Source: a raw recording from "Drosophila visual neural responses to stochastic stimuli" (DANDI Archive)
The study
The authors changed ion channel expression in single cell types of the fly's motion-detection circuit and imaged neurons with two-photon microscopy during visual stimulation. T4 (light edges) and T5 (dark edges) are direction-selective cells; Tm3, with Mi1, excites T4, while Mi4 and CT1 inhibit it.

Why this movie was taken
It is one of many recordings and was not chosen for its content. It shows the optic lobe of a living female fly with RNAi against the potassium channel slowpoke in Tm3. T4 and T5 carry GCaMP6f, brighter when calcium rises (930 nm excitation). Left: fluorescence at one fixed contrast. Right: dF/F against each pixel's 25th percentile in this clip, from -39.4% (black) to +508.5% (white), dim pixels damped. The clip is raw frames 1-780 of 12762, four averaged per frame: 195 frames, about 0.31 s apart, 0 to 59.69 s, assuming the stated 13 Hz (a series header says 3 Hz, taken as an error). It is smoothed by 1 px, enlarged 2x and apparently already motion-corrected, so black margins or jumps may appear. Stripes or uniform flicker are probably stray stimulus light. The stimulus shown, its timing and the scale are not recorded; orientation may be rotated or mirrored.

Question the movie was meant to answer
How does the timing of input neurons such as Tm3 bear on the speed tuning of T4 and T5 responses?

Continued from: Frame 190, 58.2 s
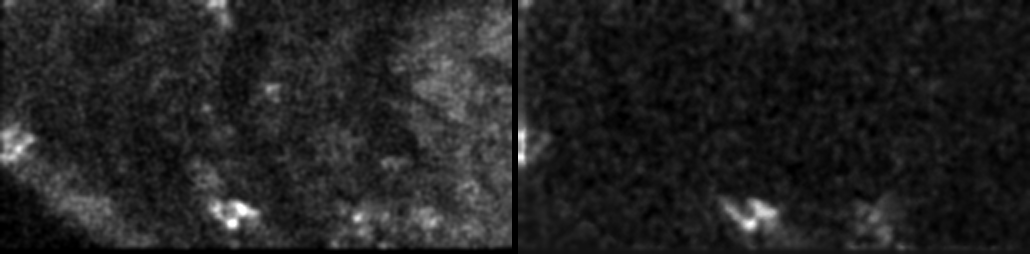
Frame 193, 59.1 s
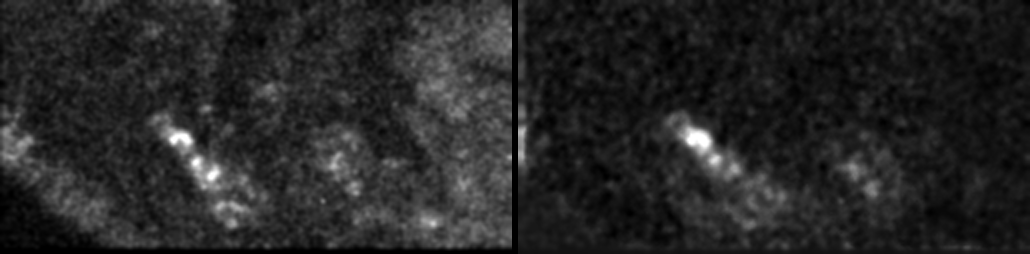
T4/T5 excitation builds in the lobed group at the field border and then moves inward, away from the border, along a beaded row. The lobed group strengthens to 58.5 s and is still at the top of the display range at 58.8 s, when two small swellings just inside it are weakly raised. By 59.1 s those two are brighter in the same places, a new swelling beyond them is strongest, and only faint ring-like profiles remain of the lobed group. A weaker group toward the broad zone shifts inward in parallel.

This replays the first bout. The dF/F patterns at 58.5, 58.8 and 59.1 s match those at 10.5, 10.8 and 11.1 s, exactly 48 s earlier, with correlations of 0.82 to 0.87. The same processes answering in the same order at the same interval points to a repeated stimulus, and random focal drift could hardly reproduce it. With swellings brightening in place, the sequence is best read as calcium entry in successive retinotopic cells under one light edge moving in the first bout's direction.

The lobed group loses somewhat more than half its rise in 0.3 s, about what GCaMP6f decay allows. Tm3's effect remains untested.

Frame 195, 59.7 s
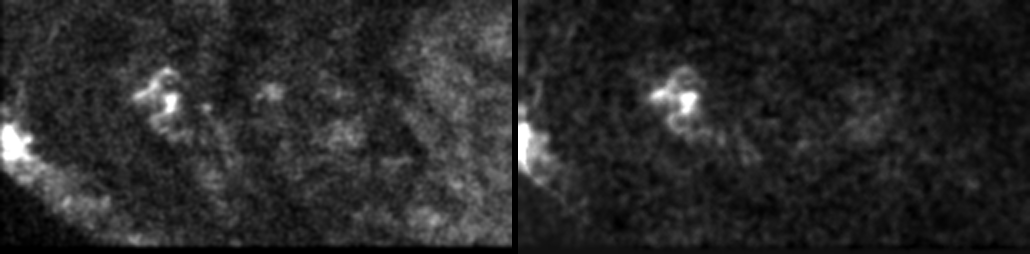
T4/T5 excitation keeps moving away from the field border, with neighbouring processes recruited in turn. At 59.4 s the strongest swelling still holds its place and near-peak brightness, while a ring-like profile just beyond it has filled into a second bright lobe. By 59.7 s both have dimmed, the lobe back to a faint ring, and two spots farther on, barely visible at 59.4 s, are strongest. Brightening in place again suggests successive calcium entry, as in retinotopic cells under a moving pattern. Toward the broad zone, an elongated process lights up farther inward at 59.4 s and is nearly down by 59.7 s.

The end of the edge band rises about fourfold above rest by 59.7 s, with a straight neurite beside it. The same end and neurite flared at 11.7 s, and the whole pattern again matches the first bout 48 s earlier, with correlations of 0.83 and 0.84. The neurite is therefore probably an active process of the band, not a sign of focal drift. The strongest swelling loses about four fifths of its rise in 0.3 s, fast for GCaMP6f, so slight movement may still sharpen some handovers.

The clip ends mid-bout. It shows a repeatable T4/T5 sequence, but without stimulus speeds or control flies it cannot reveal how Tm3 timing sets speed tuning.

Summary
T4 and T5 compute motion by comparing inputs that differ in timing; Mi1 and Tm3 excite T4, Mi4 and CT1 inhibit it. After a brief field-wide rise as the clip opened, their processes showed five bouts of calcium entry: about 7.4 to 13 s, 22.5 to 26 s, 31.4 to 36 s, 45.5 to 51 s, and from 55.7 s to the end. Neighbouring groups were recruited in turn, often along parallel paths, while earlier ones dimmed in place.

Stray light on a tissue-free corner rose during bouts one, three and five, fell during two and four, and stayed level between them. The screen therefore probably showed light edges in the odd bouts and dark edges in the even ones, one every 12 s. Since T4 answers light edges and T5 dark ones (PMC5582866), the odd bouts are probably mainly T4 and the even ones mainly T5. Activity crossed the dim tissue one way in bouts one and two and the opposite way in three and four. Bout five replayed bout one 48.0 s later (pattern correlations of 0.82 to 0.87 from 58.5 to 59.7 s). Focal drift would hardly repeat so exactly; only small sideways jumps, at 12.3 to 12.6 and 34.2 s, were clear.

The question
The movie does not answer it. In other work, blocking Tm3 cost the light-edge pathway its sensitivity to fast edges (reviewed in PMC5582866), so slower or longer Tm3 excitation could change its overlap with T4's other inputs and the speeds T4 prefers. Here I see only the output: activity swept the tissue at roughly a quarter to two fifths of the imaged depth per second and ended soon after each edge. The edge speed on the eye is unknown, only one rate per condition is seen, Tm3 is not imaged, and T4 and T5 share one indicator. At 0.31 s per frame, with a GCaMP6f half-decay near 0.3 s (PMC5138832, purified protein at 20 °C), millisecond input timing is out of reach. The alternation of light and dark edges does offer a within-fly comparison: Tm3's loss of slowpoke should affect T4's bouts more directly than T5's. Several known speeds in knockdown and control flies would be needed.

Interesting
First, the same tissue was crossed in opposite orders under the same brightening (10.8 to 12.9 s against 33.8 to 35.7 s). Opposite edge motion is the likely cause, and I am confident of the order. Whether different direction-tuned cells carry the two sweeps is unknown; the stimulus record and a layer marker would show it.

Second, the edge band led all three light bouts (peaks at 8.3, 32.0 and 56.0 to 56.6 s, about 50 to 130% above rest) but gained only 15 to 17% in the dark ones, and its end flared together with an attached neurite. It may hold T4 dendrites, which lie in medulla layer 10 (PMC6338461), with their axons or cell-body fibres leaving it. I am moderately confident; labelling T4 alone would test it.

Third, the broad bright zone changed by less than a tenth in most bouts but rose about 30% in bout three, when its outer corner doubled at 34.2 s and took until about 38 to 39 s to settle. It may prefer that edge direction, or see another part of the visual field. Receptive-field mapping would separate these.

